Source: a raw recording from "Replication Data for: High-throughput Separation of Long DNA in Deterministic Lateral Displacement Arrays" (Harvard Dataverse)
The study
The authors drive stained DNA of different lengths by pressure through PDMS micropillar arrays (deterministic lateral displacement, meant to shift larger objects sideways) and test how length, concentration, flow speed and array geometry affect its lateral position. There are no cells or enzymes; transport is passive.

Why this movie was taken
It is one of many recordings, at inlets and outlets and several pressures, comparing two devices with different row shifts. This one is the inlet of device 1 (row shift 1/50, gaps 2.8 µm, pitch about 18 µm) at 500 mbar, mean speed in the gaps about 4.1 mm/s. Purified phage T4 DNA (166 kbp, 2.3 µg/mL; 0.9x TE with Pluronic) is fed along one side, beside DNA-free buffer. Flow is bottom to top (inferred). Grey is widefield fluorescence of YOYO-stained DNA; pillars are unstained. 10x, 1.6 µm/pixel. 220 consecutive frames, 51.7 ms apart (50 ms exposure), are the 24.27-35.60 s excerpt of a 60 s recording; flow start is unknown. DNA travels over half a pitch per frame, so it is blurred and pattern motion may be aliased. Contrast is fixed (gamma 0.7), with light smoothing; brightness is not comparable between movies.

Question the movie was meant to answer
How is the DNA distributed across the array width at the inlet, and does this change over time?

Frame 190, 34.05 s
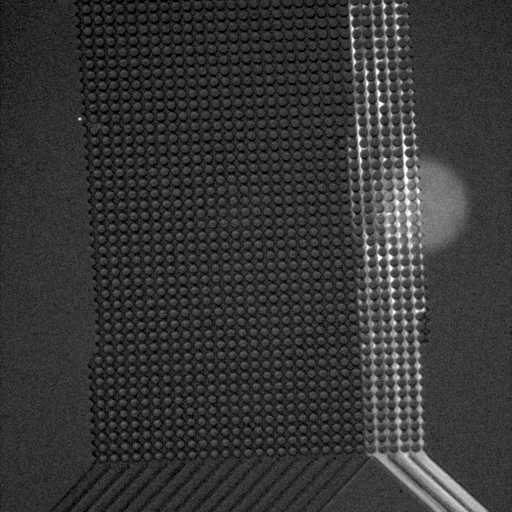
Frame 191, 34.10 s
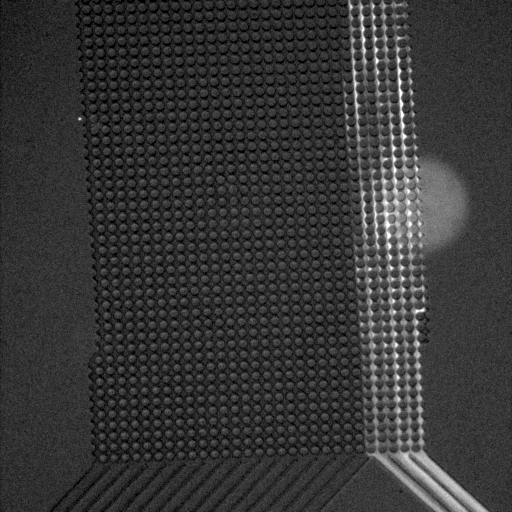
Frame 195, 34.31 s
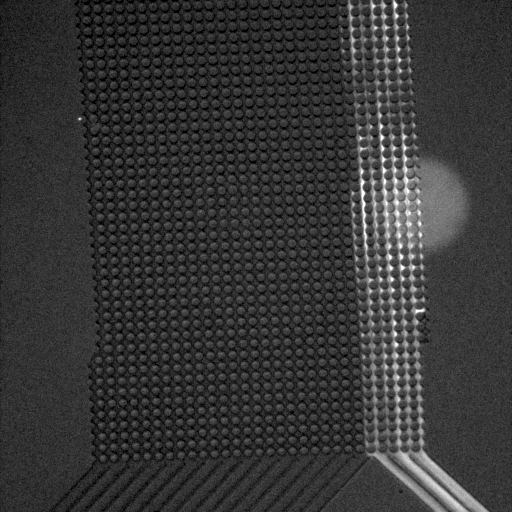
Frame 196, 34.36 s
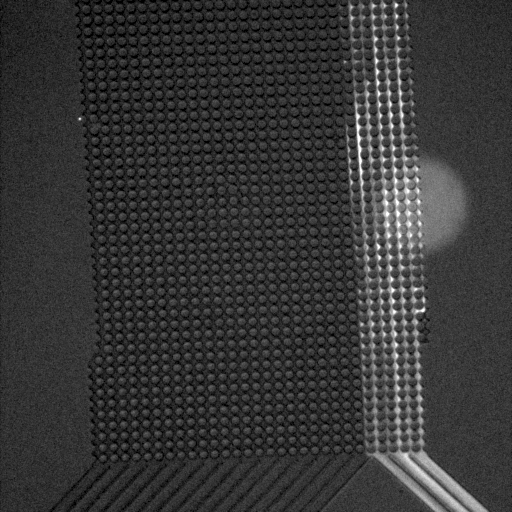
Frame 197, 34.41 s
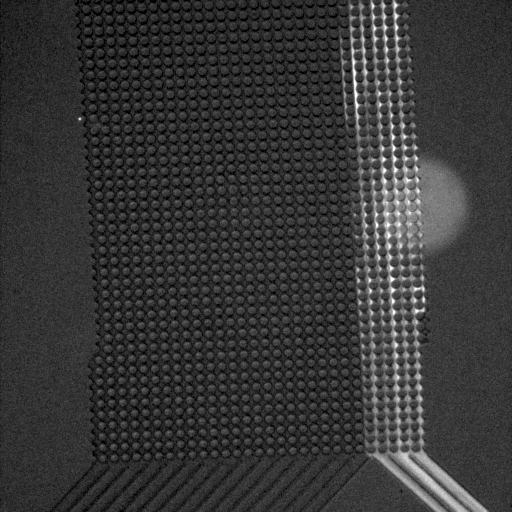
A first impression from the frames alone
Very dilute T4 DNA bunches along the flow into travelling rich and poor stretches, not only between lanes. The frames show dense strands forming, moving about five to six rows per frame and leaving, followed by a stretch that is DNA-poor in nearly every lane. By the earlier measurement, DNA summed across the band there falls to about 60% of usual, so sideways exchange within the band cannot account for it. The feeds and first rows stay comparatively even. The feed is 2.3 µg/mL, by my estimate several-fold below coil overlap, whereas the concentration waves in the background-cited work (PMC10893274) were seen at about 400 µg/mL. Coils stretched by the flow may interact at a far lower nominal concentration than relaxed coils; that cause is inference. Brightness could also rise where DNA moves more slowly, so 'rich' may partly mean 'slow'.

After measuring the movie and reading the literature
Dilute DNA turns patchy between pillars
In one movie, long and thinly diluted DNA enters a forest of tiny pillars almost evenly, but within about 35 pillar rows all five measured lanes carry it two to three times more patchily, mostly each lane on its own, and the cause is untested.

What is missing comes first: short DNA, a dilution series, tracer beads, short exposures and a replicate would be needed to name a cause, and none is available. The only other movie could not test the effect.

What is seen is firm. DNA enters almost evenly and becomes patchier as it travels. In five of five measured lanes of this one movie the fluctuation grows 2.2-3.2-fold between the first rows and the far end of the view, about 35 rows on; the band sum grows 2.8-fold (95% interval 2.5-3.1). The growth holds in each third of the excerpt, with wider masks and without undoing the display gamma. Lamp, glow and camera noise are below 1%. The patches move downstream at 1.2-1.75 mm/s, 3.6-5.1 rows per frame, close to the liquid speed I infer between the pillars.

The first reading needs narrowing. The poor stretch around frame 195 is real, with all five main lanes low, but it is what the tail of a movie-long fluctuation should give. The lanes are nearly independent, with a weak co-ordination already present at entry, so this is lane-by-lane patchiness that adds up, not a wave. The downstream streak length matches smear over the 50 ms exposure.

The growth suggests that molecules influence one another. Independent molecules stay randomly spaced; simulations with varied speeds or brief stops give 3-5% at every distance, whereas clumps of ten give 11%, as seen downstream. The channel depth is assumed, so 'ten' is rough. Mutual snagging, hydrodynamic coupling and shedding from stagnation zones fit equally.

Several measurements pull the other way. Upstream of debris on the wall the lanes gain only 5-19%, and growth steepens level with it. The debris is far from the lanes that grow most and its brightness tracks the band weakly, but trapping and release remain a serious rival. Followed patches do not simply amplify (slopes 0.68-0.83), and in the middle of the view patches are shorter than the blur predicts.

The source paper kept this sample dilute (C/C* about 0.15) and describes only its sideways distribution. It reports along-stream instability at C/C* about 8.8, calls a 0.064 stream stable, mentions instabilities in a mixture near 0.5-0.6, and postulates 'super-molecules'. Blobs shed down single columns are known at about four times overlap (PMC10893274). New here is a measured, lane-wise rise at low concentration, in one movie, with its cause open.

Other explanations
1. Trap-and-release from pillars or wall debris, or a local flow disturbance there: ~28%. For: bright pulsing debris at y~290-310; growth steepens at that level in all lanes. Against: some growth upstream in 5 of 5 lanes; far lanes 1-3 grow as much as or more than lanes 4-5; debris brightness correlates weakly with the band (|r|<=0.24). Not excluded.
2. Counting noise plus feed patchiness: fits the entry level (high-pass feed against y=420 r=0.58, only 0.19 at y=100) and the null size, not the rise. ~5%.
3. Pump pulsation: predicts common change in all lanes; correlations 0.03-0.08 and advected pattern. ~3%.
4. Imaging: lamp, glow, gamma, clipping and mask excluded; faster downstream motion adds blur, which should lower the CV. Depth and focus effects untested. ~5%.
5. Independent single-molecule stops: simulated, no growth. ~3%.
6. Device-wide elastic wave: lanes unsynchronised; frame-to-frame autocorrelation -0.09 to +0.16. Aliasing could hide a fast rhythm. ~6%.

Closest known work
Nearest: PMC9611613 (source, opened): same DNA and device; along-stream concentration pulsing at 23 ug/mL, C/C*~8.8, and the 'super-molecule' idea. Left as new: a measured rise of patchiness with distance, lane by lane, at C/C*~0.15, in one movie.
PMC10893274 (passages opened): lambda DNA, 400 ug/mL, C/C*~4; waves, and in sparse arrays blobs that grow at pillars and shed down a column without lateral synchrony. Same lane-wise character; differs in concentration and in blobs imaged directly.
PMC10603618 (passages opened): lambda DNA above overlap, triangular pillars; waves and blobs above De~100-200. Differs in concentration and geometry.
PMC6465312 (abstract only): ring DNA fluctuates in extensional flow with linear polymer at 0.025 C*; conformation, not bunching.
PMC9003297 (abstract only): simulation framework; not compared with this result.

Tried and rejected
- Band-wide synchronised wave as main cause: lanes nearly independent.
- Sideways exchange: no strong anticorrelation, and the sum is not flat.
- DNA leaving the mask; lamp, glow, noise, duplicates; gamma and clipping.
- Poisson nulls with speed spread or transient stops: flat with distance; clump control reproduces the level.
- Frames 190-199 as a special episode: tail of a movie-long fluctuation.
- Simple amplification of each patch: slopes below 1.
- Debris as the only source: weakened, NOT rejected.
- Other movie unsuitable; none else offered.
- Ten searches; none returned DNA bunching below overlap in a pillar array.
- Raw-data handling: 50 ms exposure sets streak length and aliases motion; 0.5 px smoothing and fixed contrast cannot create the growth; the 11 s excerpt was chosen, but growth holds in each third.

